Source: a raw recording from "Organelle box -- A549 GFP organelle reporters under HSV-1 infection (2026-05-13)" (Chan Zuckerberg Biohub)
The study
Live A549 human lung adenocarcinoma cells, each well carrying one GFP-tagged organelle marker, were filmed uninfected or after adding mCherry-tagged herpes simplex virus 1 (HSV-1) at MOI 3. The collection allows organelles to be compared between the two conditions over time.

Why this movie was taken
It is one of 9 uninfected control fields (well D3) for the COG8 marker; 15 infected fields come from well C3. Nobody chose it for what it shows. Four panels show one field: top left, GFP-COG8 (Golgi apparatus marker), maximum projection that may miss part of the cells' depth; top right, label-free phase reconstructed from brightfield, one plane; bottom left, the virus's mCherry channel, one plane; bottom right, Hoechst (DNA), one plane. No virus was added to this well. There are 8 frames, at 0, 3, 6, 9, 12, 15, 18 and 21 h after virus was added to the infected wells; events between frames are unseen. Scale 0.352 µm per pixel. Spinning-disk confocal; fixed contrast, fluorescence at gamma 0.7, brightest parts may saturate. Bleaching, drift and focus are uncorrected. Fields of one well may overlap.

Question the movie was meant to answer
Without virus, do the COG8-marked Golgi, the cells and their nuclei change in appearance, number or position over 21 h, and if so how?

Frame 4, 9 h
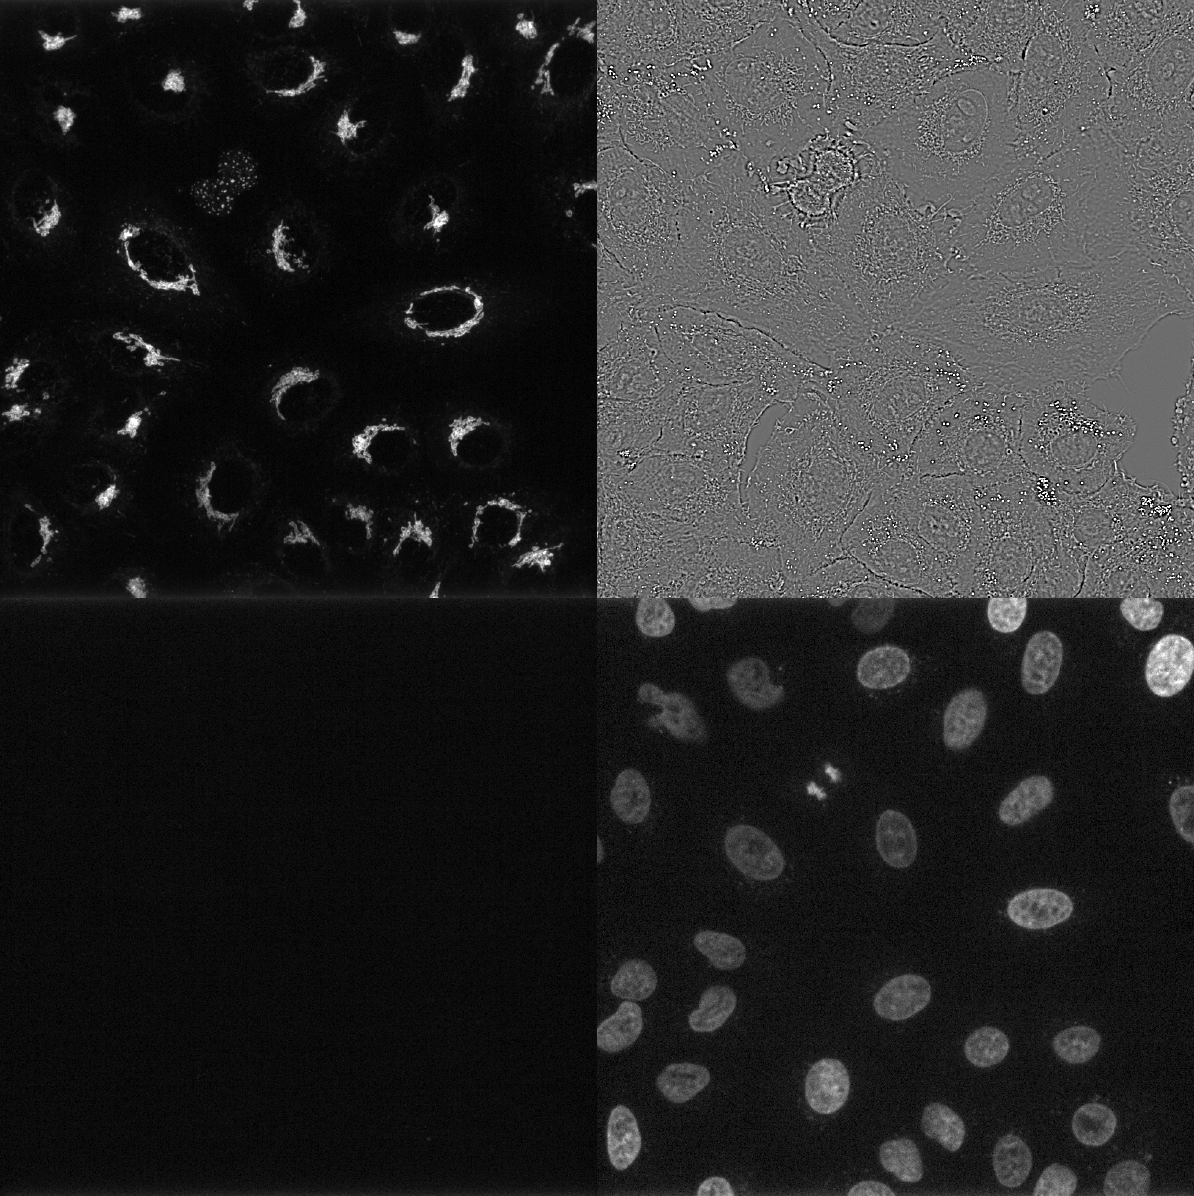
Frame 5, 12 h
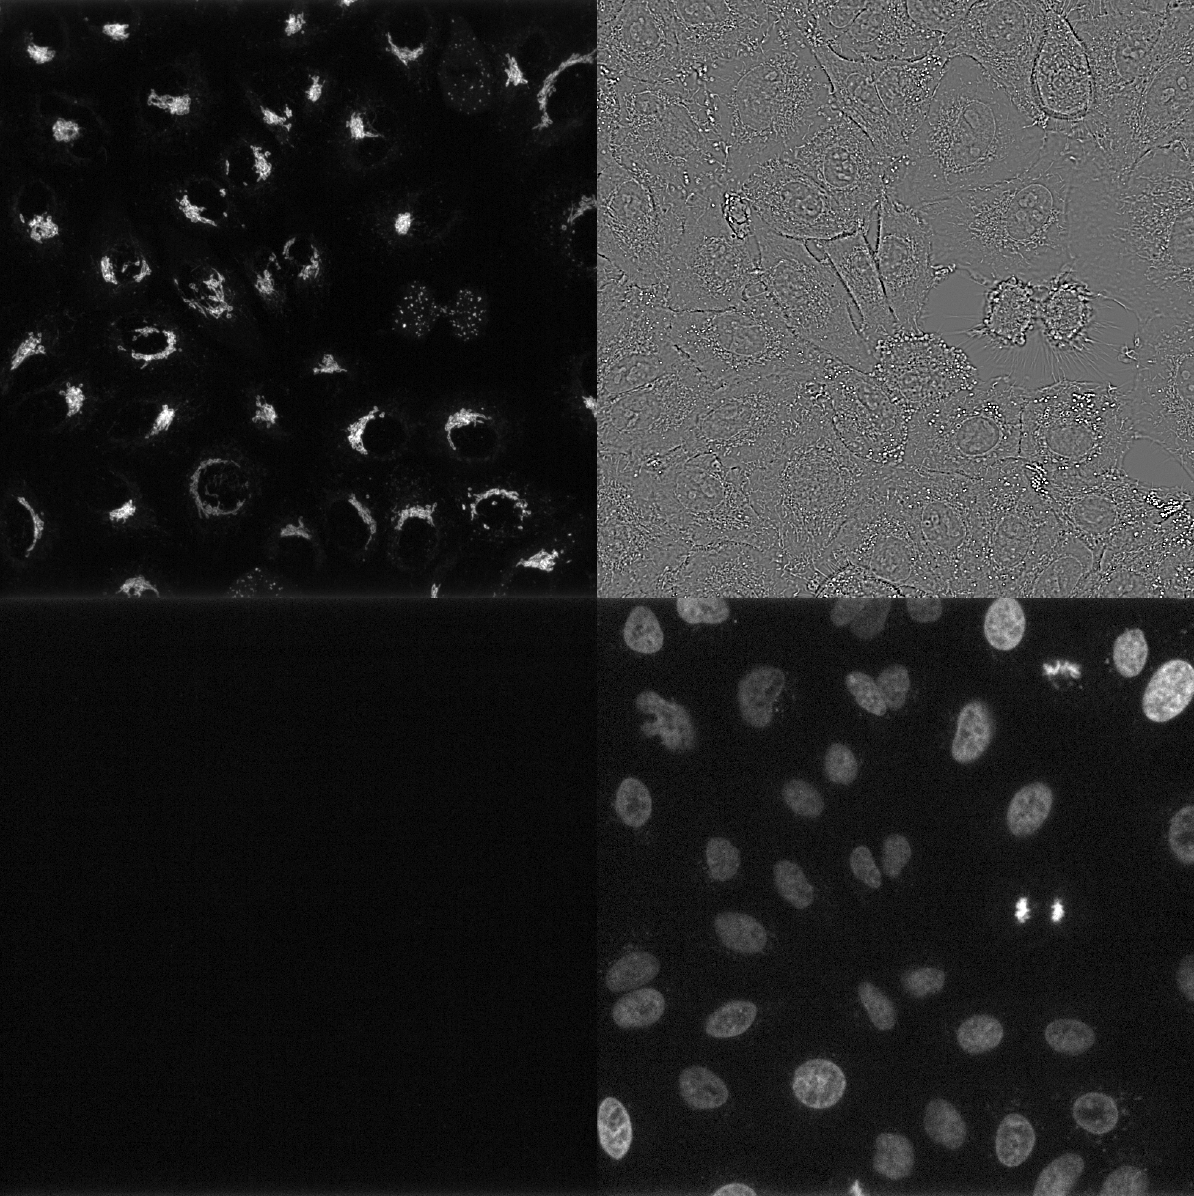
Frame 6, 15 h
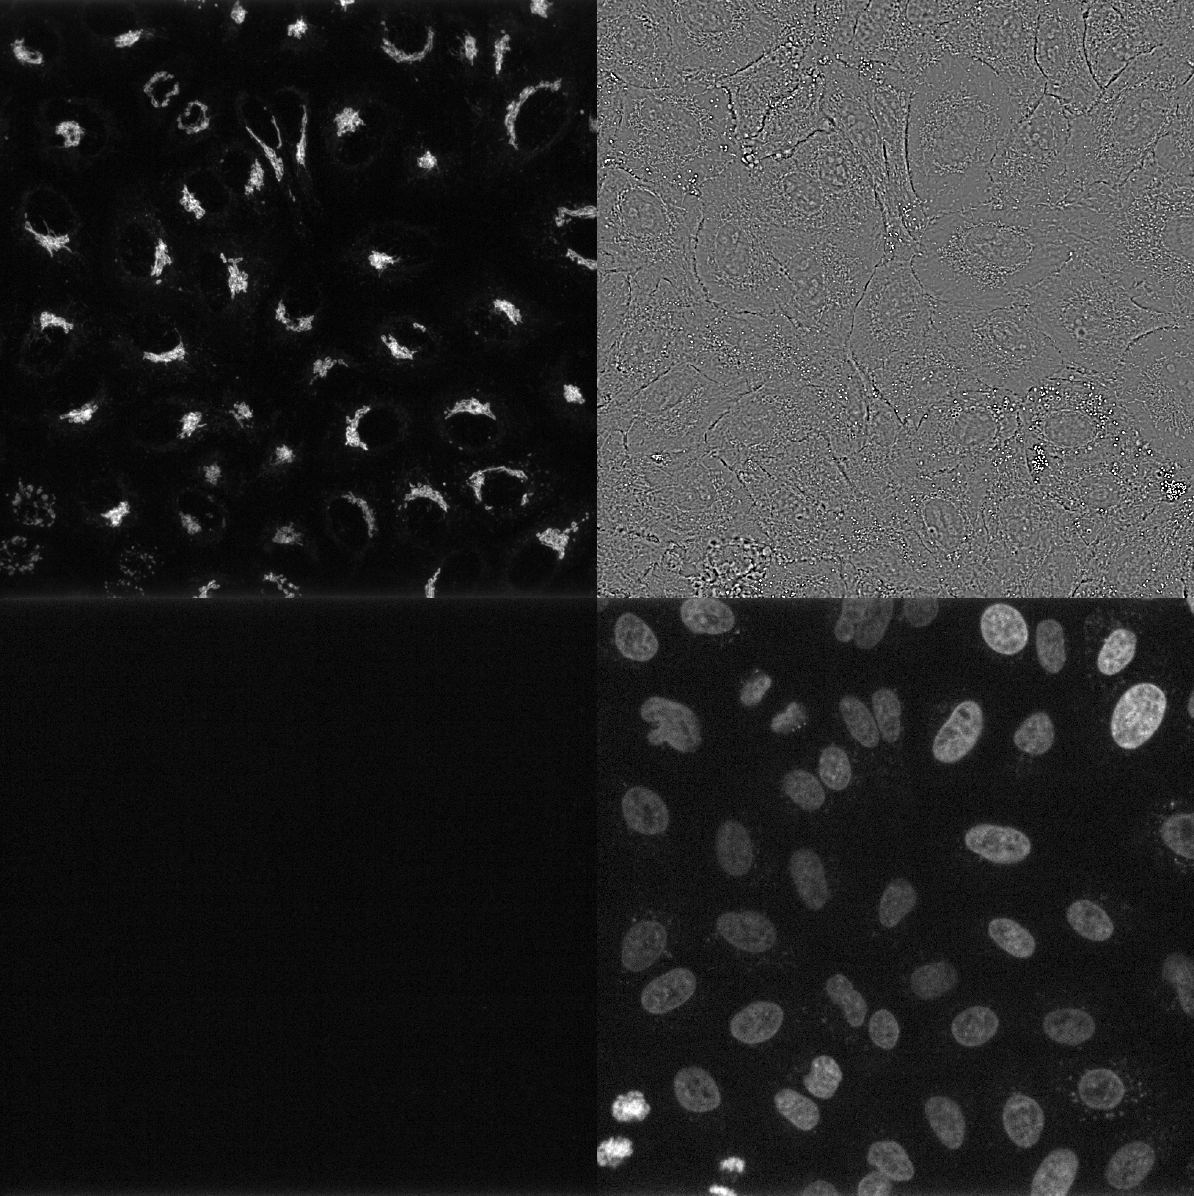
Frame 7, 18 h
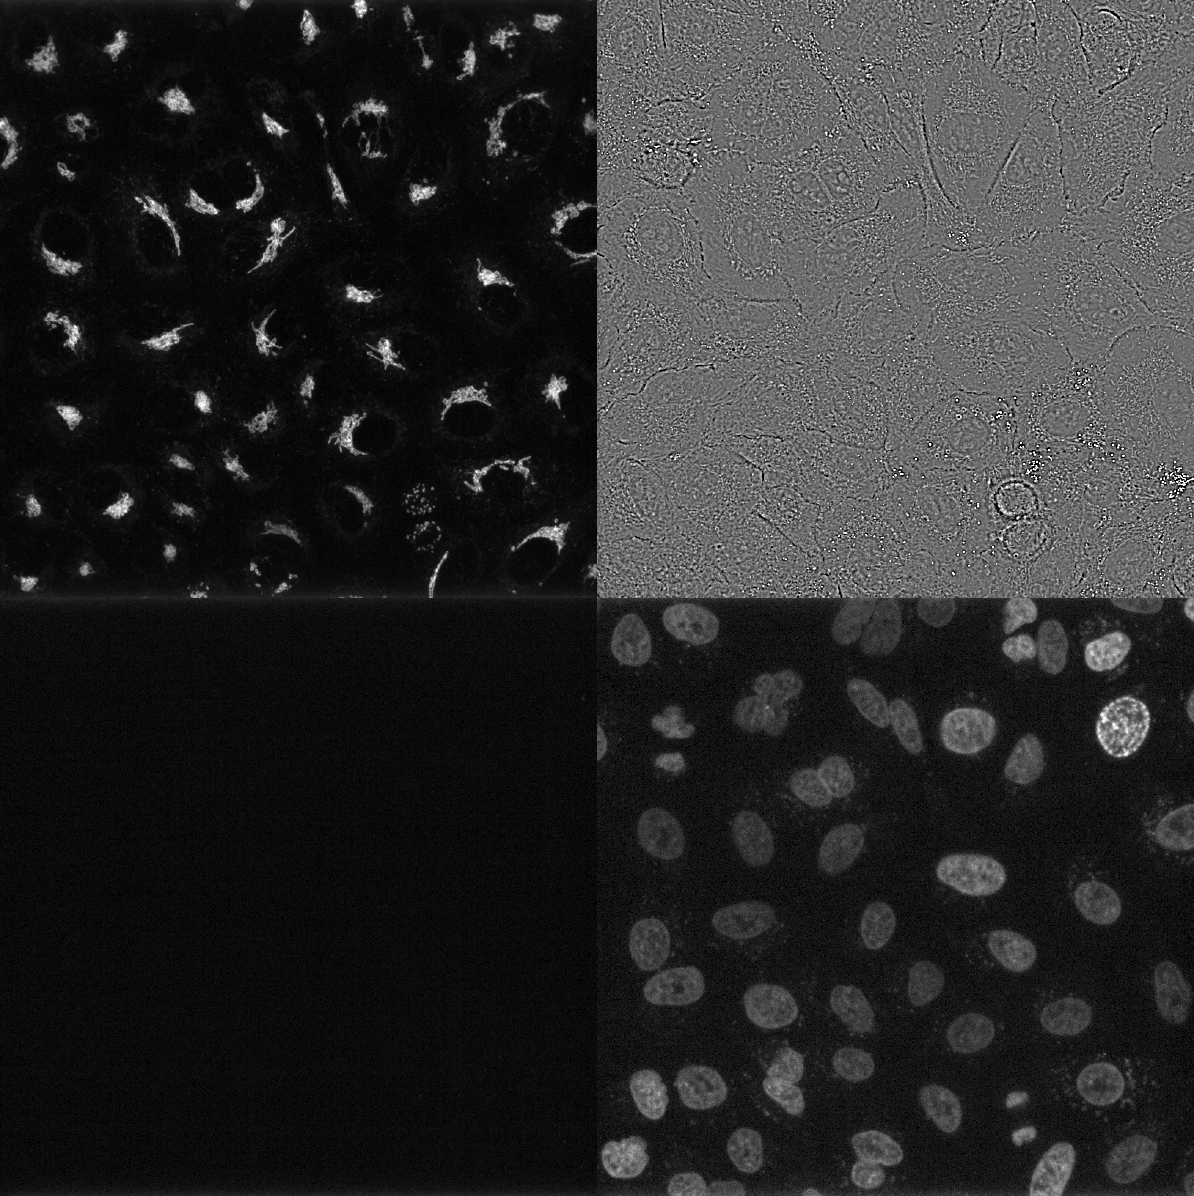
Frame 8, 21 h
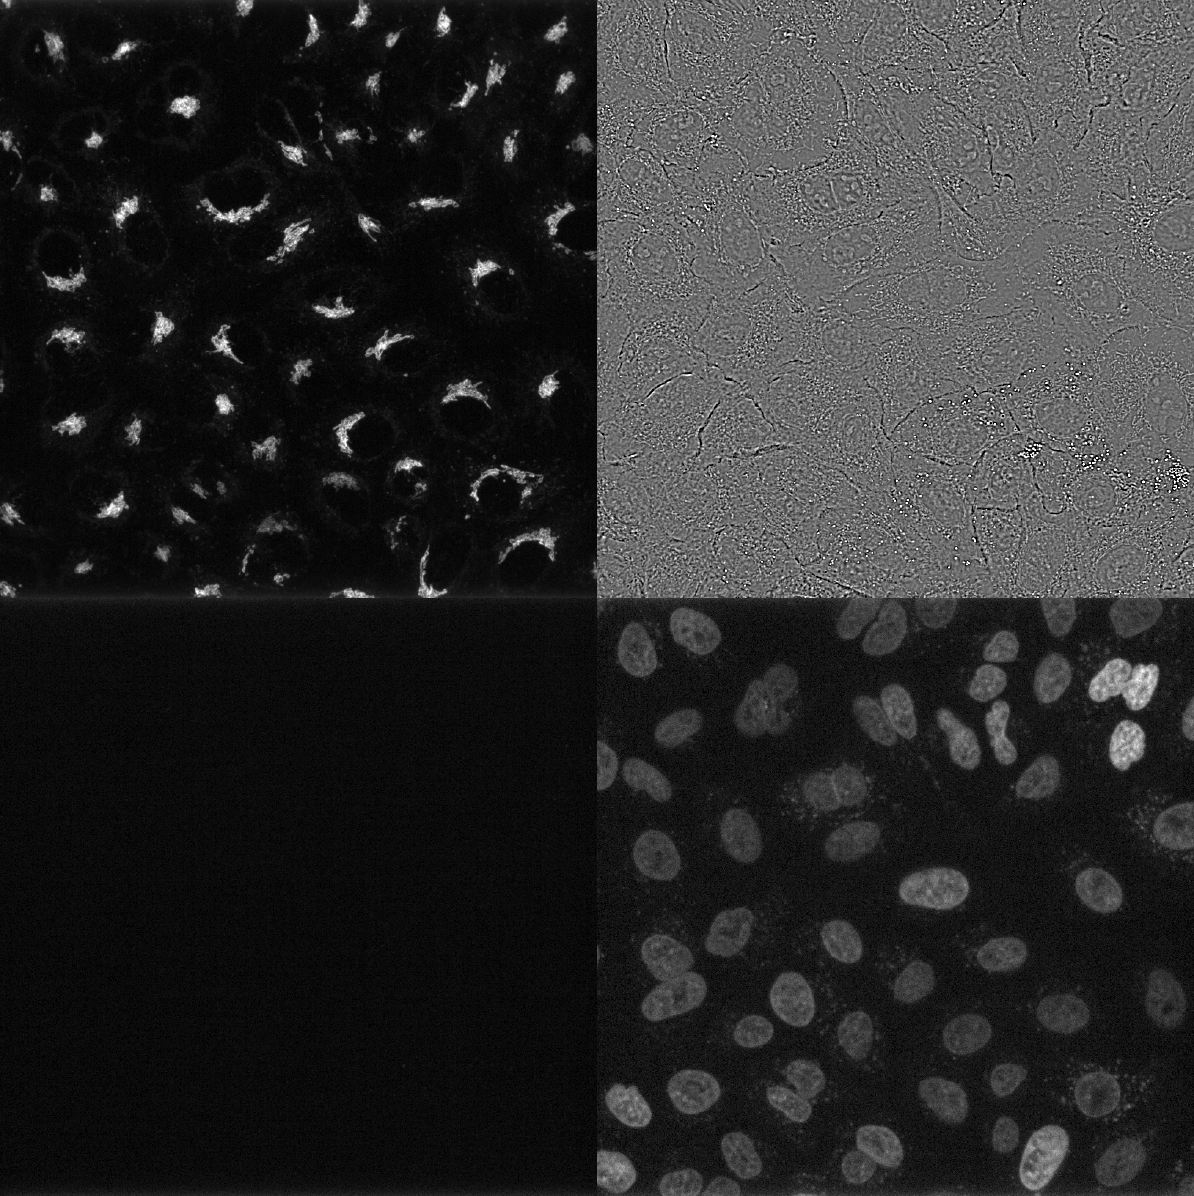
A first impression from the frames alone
Two apparently separated daughters become one lobed nuclear mass with one Golgi cluster, suggesting reversed cytokinesis. Frames: the notched nucleus is replaced at 15 h by two compact, ragged nuclei with a boundary between them and a small COG8 ring each. At 18 h a single multilobed nuclear mass has one Golgi cluster among its lobes, and this persists at 21 h. Known: an obstructed or unstable midzone can make a cleavage furrow or bridge regress. Inference: the cells refused and their Golgi joined within 3 h. Overlapping daughters remain possible because Hoechst is a single plane.

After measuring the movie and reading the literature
A dividing cell's two halves apparently rejoin
In an uninfected human lung cancer cell culture, one cell split into what looked like two daughters with a border between them and a Golgi each, but three hours later there was one lobed nuclear mass around a single Golgi cluster, so the division probably failed late, although two overlapping daughters cannot be ruled out.

The test this claim most needs, a membrane marker or z-stack between the nuclear lobes, cannot be run on these files, and the phase border test turned out to be insensitive.

In this uninfected field the right-hand of two indented cells at upper left has one Golgi cluster at 12 h. At 15 h it has become two small nuclei (107 and 109 um2), each with a COG8 ring, with a dark phase border between them. At 18 h there is one lobed nuclear mass of 362 um2 within 4 px of the daughters' former midpoint, around one Golgi cluster. This persists at 21 h. That appearance is confirmed, in 1 cell.

What does it mean? The Golgi is the best evidence. Clusters go 1-2-1-1, and totals go 216k, 99k + 106k, 237k, 260k: nearer to both daughters than to one. This is approximate, since high thresholds lose the thin rings and undivided neighbours vary by up to about 30%. The border score falls from 4.81 to 1.73 and 1.61, but only 4 of 14 other neighbour readings pass the same test, so a real border between flat cells could be missed.

The main rival is two daughters overlapping, their Golgi superimposed by the maximum projection. The projection and single-plane nuclei could produce this picture (about 18%), though it must hold in two frames. An identity swap with the left neighbour, which divides by 18 h, is about 3%: Hoechst sums fit it slightly better, but it needs moves of 90-130 px when most linked nuclei moved under 30, and the 18 h pair is rounder than the 15 h pair.

I therefore hold late furrow regression at about 75%. Regression, completion of abscission and the cause are untested; no DNA bridge is visible in the imaged plane. Of 9 pairs followed by eye in uninfected fields, 1 did this, 1 may have done so more slowly and 7 stayed two.

The record has no paper. The nearest opened paper, PMC11090133, shows full ingression then regression within 0.5 to 2.5 h of furrowing onset in human hepatocyte organoids, without DNA in the cleavage plane. This is a probable new case of that known kind. What remains new is the Golgi view: two rebuilt rings becoming one cluster within 3 h, which my searches did not find in print but which known Golgi positioning predicts. It illustrates, in a single event, and does not establish a phenomenon.

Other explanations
1. Separate daughters overlapping, with their Golgi superimposed by the projection: about 18%. For: Hoechst and phase are one plane, GFP is a maximum projection, and real borders between flat cells are often undetected. Against: the two Golgi would have to stay superimposed at 18 and 21 h; the 7 other separate pairs followed by eye kept two Golgi.

2. Identity swap with the left-hand indented cell, which divides by 18 h: about 3%. For: that cell was large and lobed at 15 h, and single-plane Hoechst sums fit a swap slightly better (left cell 315k to mass 247k, daughters 221k to pair 212k; without a swap 315k to 212k and 221k to 247k). Against: moves of roughly 90-130 px are needed when 90% of linked nuclei moved under 30 px (links over 60 px were left out of that statistic); the 18 h pair looks rounder, earlier in mitotic exit, than the 15 h pair; Golgi totals would fall from 205k to 140k.

3. One daughter lost and the other grown: about 2%. Against: its Golgi would have to rise 2.3-fold and its nuclear area 3.3-fold in 3 h. Debris was not measured.

4. Fusion of fully separated sisters: about 2%; cannot be told from regression here.

5. Drift or splicing: unlikely; median shift is about 3-5 px. No virus was added to this well.

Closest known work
NEAREST: PMC11090133 (opened). Human hepatocyte organoids: furrows ingress fully, a midbody forms, then the membrane regresses 0.5 to 2.5 h after furrowing onset in the 5-8% of M phases that are endomitotic, with no DNA in the cleavage plane. Same: apparent separation, then a joined cell on a timescale that fits our 3 h gap. Differs: hepatocytes, membrane and tubulin markers, 5 min interval; no Golgi in the passages I read. What is left as new: the Golgi view, 1 event, in A549.

PMC5438690 (passages): binucleation by failed cytokinesis in tumour spheroids, with misoriented division. PMC4910772 (passages): nanotubes disturb cytokinesis in MDA-435; virtually no multinucleated untreated cells. PMC10941482 (passages): blocking Golgi unlinking in G2 causes binucleation; opposite causal order, fixed cells. PMC5412395, PMC5192180 (not opened, search text only): cytokinesis failure with v-Src; abscission-checkpoint failure with binucleate outcome.

No paper filming two rebuilt Golgi joining after furrow regression came up in 6 searches of titles and abstracts.

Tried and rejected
Border loss as decisive evidence: rejected after the neighbour control (4 of 14 pass). Exact Golgi conservation: not claimed, as it fails at high thresholds and neighbours vary by up to about 30%. Integrated Hoechst as ploidy: rejected, one plane and fading intensity. Nuclear area as proof of doubling: 362-374 um2 is near the largest convex nuclei in those frames (364-387). Parental indentation as a predictor: the more indented neighbour divided successfully. Chromatin bridge as cause: not seen. Second sister pair: possible only; its border score never passes the 95th percentile, even at 12 h when its Golgi were apart. Overlapping field to re-image the event: none among those opened.

